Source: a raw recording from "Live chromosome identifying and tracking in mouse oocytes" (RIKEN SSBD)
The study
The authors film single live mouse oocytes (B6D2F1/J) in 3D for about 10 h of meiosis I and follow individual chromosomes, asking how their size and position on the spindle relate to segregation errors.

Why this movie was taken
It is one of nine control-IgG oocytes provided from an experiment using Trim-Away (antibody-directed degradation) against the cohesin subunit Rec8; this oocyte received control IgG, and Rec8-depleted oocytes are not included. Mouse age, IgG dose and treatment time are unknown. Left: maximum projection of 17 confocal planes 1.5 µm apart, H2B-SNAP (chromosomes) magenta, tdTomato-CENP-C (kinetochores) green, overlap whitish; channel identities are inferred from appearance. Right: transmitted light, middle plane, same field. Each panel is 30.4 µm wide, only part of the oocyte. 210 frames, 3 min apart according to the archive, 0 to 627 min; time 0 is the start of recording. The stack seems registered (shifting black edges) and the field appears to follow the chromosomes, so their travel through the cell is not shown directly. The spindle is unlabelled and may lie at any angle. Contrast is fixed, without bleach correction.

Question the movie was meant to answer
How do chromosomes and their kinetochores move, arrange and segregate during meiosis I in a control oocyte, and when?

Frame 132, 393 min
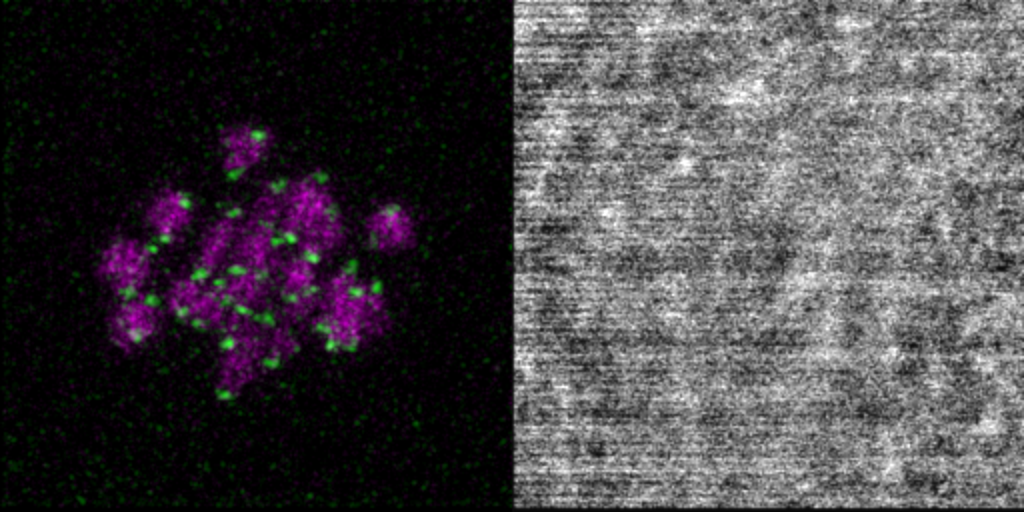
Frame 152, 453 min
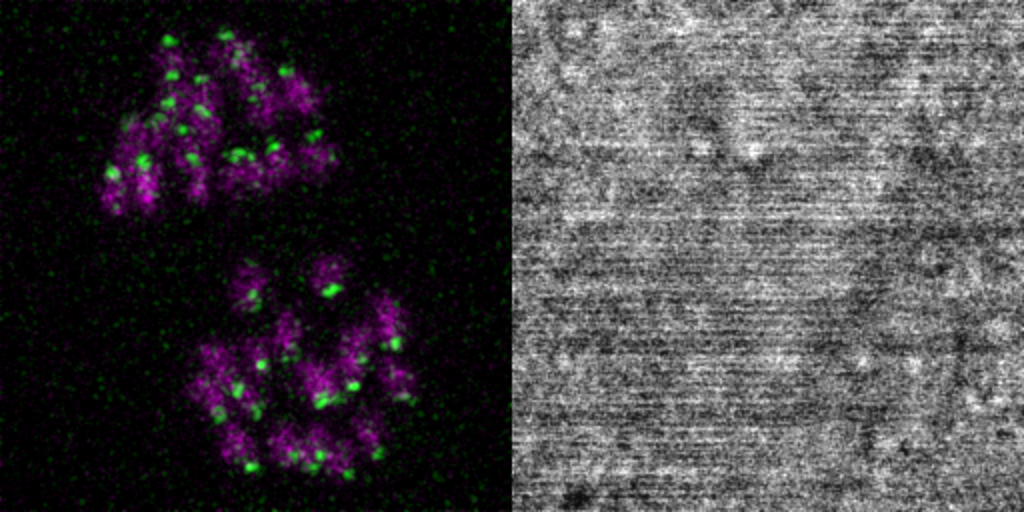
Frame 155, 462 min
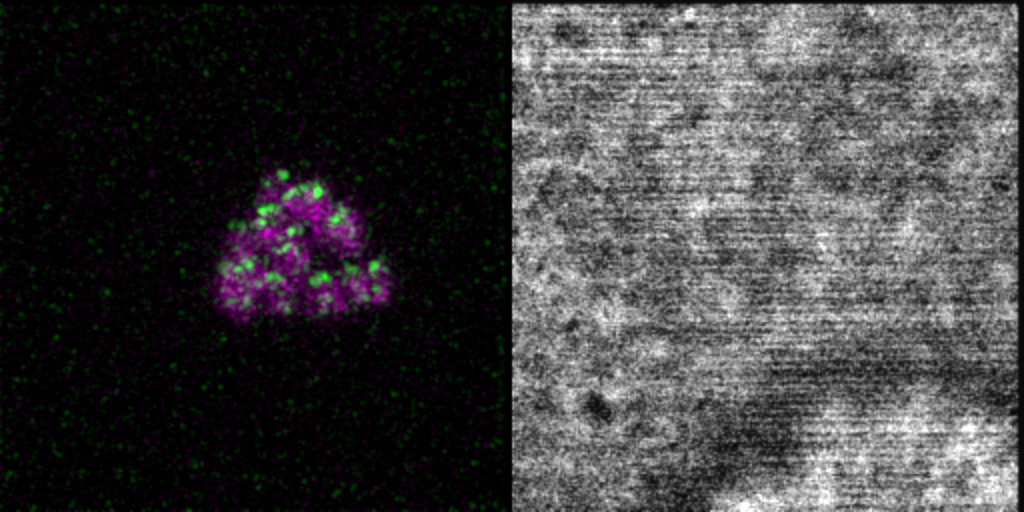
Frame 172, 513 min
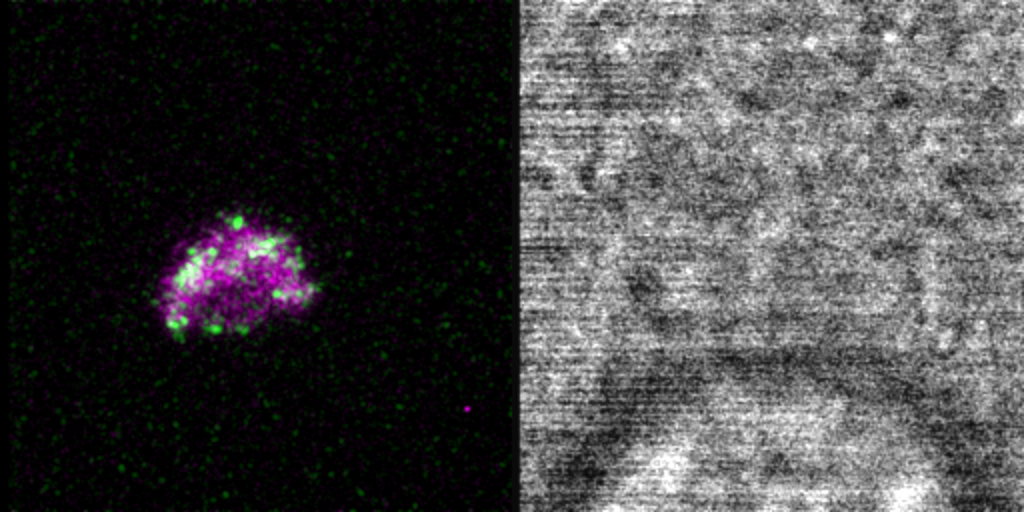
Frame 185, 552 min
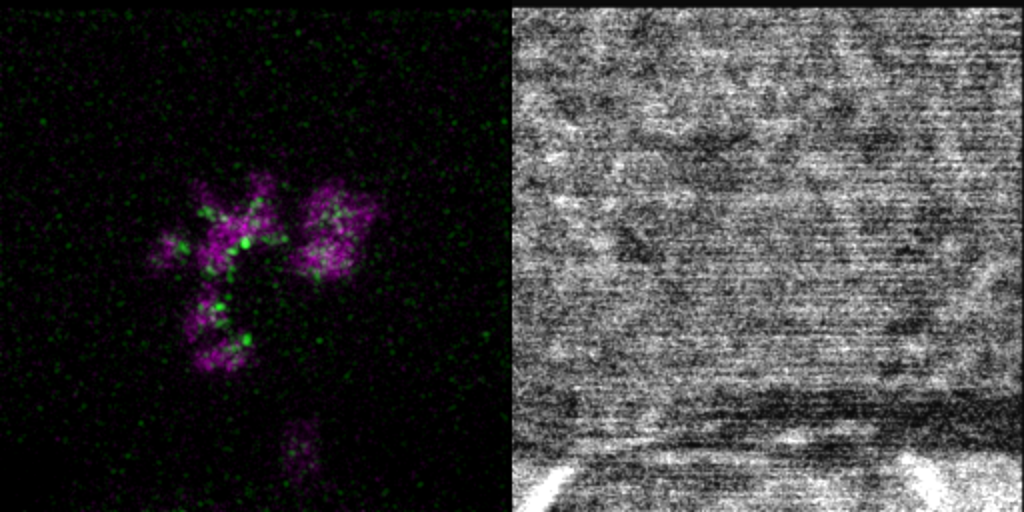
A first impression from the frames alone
Bivalents displaced toward one pole may supply the homologs that trail toward the other. Seen: at 447 min two rounded bodies sit at the upper end of the group, and three minutes is enough for anaphase to begin. At 453 min two chromosomes trail in the lower set, on the side facing the upper set, with CENP-C foci toward their own pole. By 462 min the upper set has a triangular outline with a poleward apex. Inference: if the two upper bivalents were bioriented but off-equator, their upper homologs would lead and their lower homologs would travel farthest. That would explain both the apex and the trailing pair without merotely or residual cohesion. The notes record the off-equator bivalent and the trailing pair but do not connect them. Main rival: the plate is tilted, and the same protruding edge appears in both sets by simple translation.

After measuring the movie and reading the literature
Trailing chromosome pair: slanted view probably explains it
In one mouse egg cell, two chromosome pairs stick out at one edge just before division and two chromosomes trail just after, but whether the first produce the second could not be shown, because filming a flat group of chromosomes at a slant gives much the same picture.

The test that would decide this, each chromosome's position along the spindle in 3D, cannot be run: only maximum projections are provided. A second test, whether the trailing chromosomes match the leaders as partners, was run and came out no better than chance.

What is seen is largely as the first reader described. Two rounded pairs lie at the upper end just before anaphase, and at 453 min two lower-set chromosomes sit 2.3-2.5 µm behind the next one, their kinetochores facing their own pole. The upper set has a poleward apex. The two upper pairs are less distinct than they look: the gap behind them is clear at frames 146, 149 and 150, depends on settings at 148, and is small at 147 and 151.

The proposed link is not established. Shifting the trailing pair back by the distance between the sets lands within about 2 µm of upper-set chromosomes, but so do most lower-set chromosomes, and 4-5 of 23 arbitrary rotations do as well for this pair. The outer edge of the upper set does follow the inner edge of the lower set (r = 0.85, above all shifted controls). A real axial offset and a slanted plate both predict that.

Slant is the more likely main cause. Chromosomes spread nearly as far along the projected axis as across it, kinetochore spacing along the axis is short compared with another oocyte, and both sets share an apex and a flat lower row. Several results count against slant alone. The sets are no closer in projection than in L1 (15.5 against 13.8 µm); the upper set is narrower along the axis than the lower; and a simulated flat disc gives an end gap this large in 4-13% of runs at 45-60° and under 1% at 30°. Projection could thus have produced the finding, but only with a steep tilt, and tilt was inferred, not measured.

Other movies do not rescue the idea. Of three oocytes with an anaphase, the edge correlation beats its controls in one, the main movie. L1 shows a pair protruding about 3 µm beyond its neighbours before anaphase, then a leader and a trailer nearby, but its edge correlation is -0.17 and a second trailing chromosome has no displaced parent. L4 is matched by a shifted control; L2 did not divide while filmed.

I put tilt at about 60%, true offset at 22%, independent lag at 13%. The source paper was not readable. The nearest paper opened, on mouse meiosis II, found most laggard-producing chromosomes among normal ones. What remains new is an untested proposal about one oocyte.

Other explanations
(a) Truly off-equator bioriented bivalents (about 22%). For: edge correlation in this movie; the trailing gap is larger than most simulated discs; a bivalent protrudes by about 3 µm in L1. Against: the mate match is no better than chance; the pre-anaphase gap is unstable between frames; L1 fails the edge test and one of its two trailing chromosomes had no visibly displaced parent. Real offset and tilt give the same 2D shift, so none of the positive results separates them. (b) Independent lag of two chromosomes from attachment or cohesion (about 13%). For: the trailing gap itself; a failed mate test leaves lag open. Against: foci face their own pole and no chromatin bridge is visible, but microtubules are unlabelled. (c) Registration, splicing or bleaching (below 5%): shifts move both sets together, and the trailing pair is present in two consecutive frames. Missed or merged peaks could exaggerate the gaps, especially before anaphase.

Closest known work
Nearest: PMC6680117 (opened, passages). 3D tracking in mouse anaphase II; 9 of 13 laggard-producing chromosomes lay among normal ones before anaphase, with no preferred position relative to the spindle axis. Same question; differs in being meiosis II, in 3D, and in not treating a leading partner in the passages read. It speaks against the reader's idea as a general rule. PMC8629432 (opened, passages): lag scored as distance from the cluster centre in human mitosis; weaker evidence for metaphase plate distance than for inter-sister distance as a predictor. PMC12457643 (opened, passages): mouse meiosis I, same research line; inner and outer equator differ in stretching; offset and lag not tested in the passages read. PMC3898714 (opened, passages): states that meiosis I is unaffected by rare misaligned bivalents. Left as new: only the untested proposal that leader and trailer are partners sharing one offset in meiosis I.

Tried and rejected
Mate matching by translation: no better than chance; assignment over the whole sets was 1.42-1.57 µm for translation, 1.41-1.61 for the perpendicular mirror, 1.39-1.60 for the best rotation. Whole-patch correlation: uninformative in the main movie (0.60 against 0.59-0.62), and favouring the axial mirror in L1 (0.82 against 0.73). Set-midpoint correlation: 0.12, -0.46, 0.76 in main, L1, L4. Pre-anaphase midpoint against mean post-anaphase midpoint: 0.83, 0.57, 0.04, not separable from tilt. Leave-two-out outlier score: 2.9-4.0 at 148-150, biased because the extremes were left out. Mirror-lag test: near zero in all three (0.03, 0.12, 0.03), so it supports neither side. Homolog tracking through 150-152 was not done: 3 min steps and projection leave identity ambiguous.

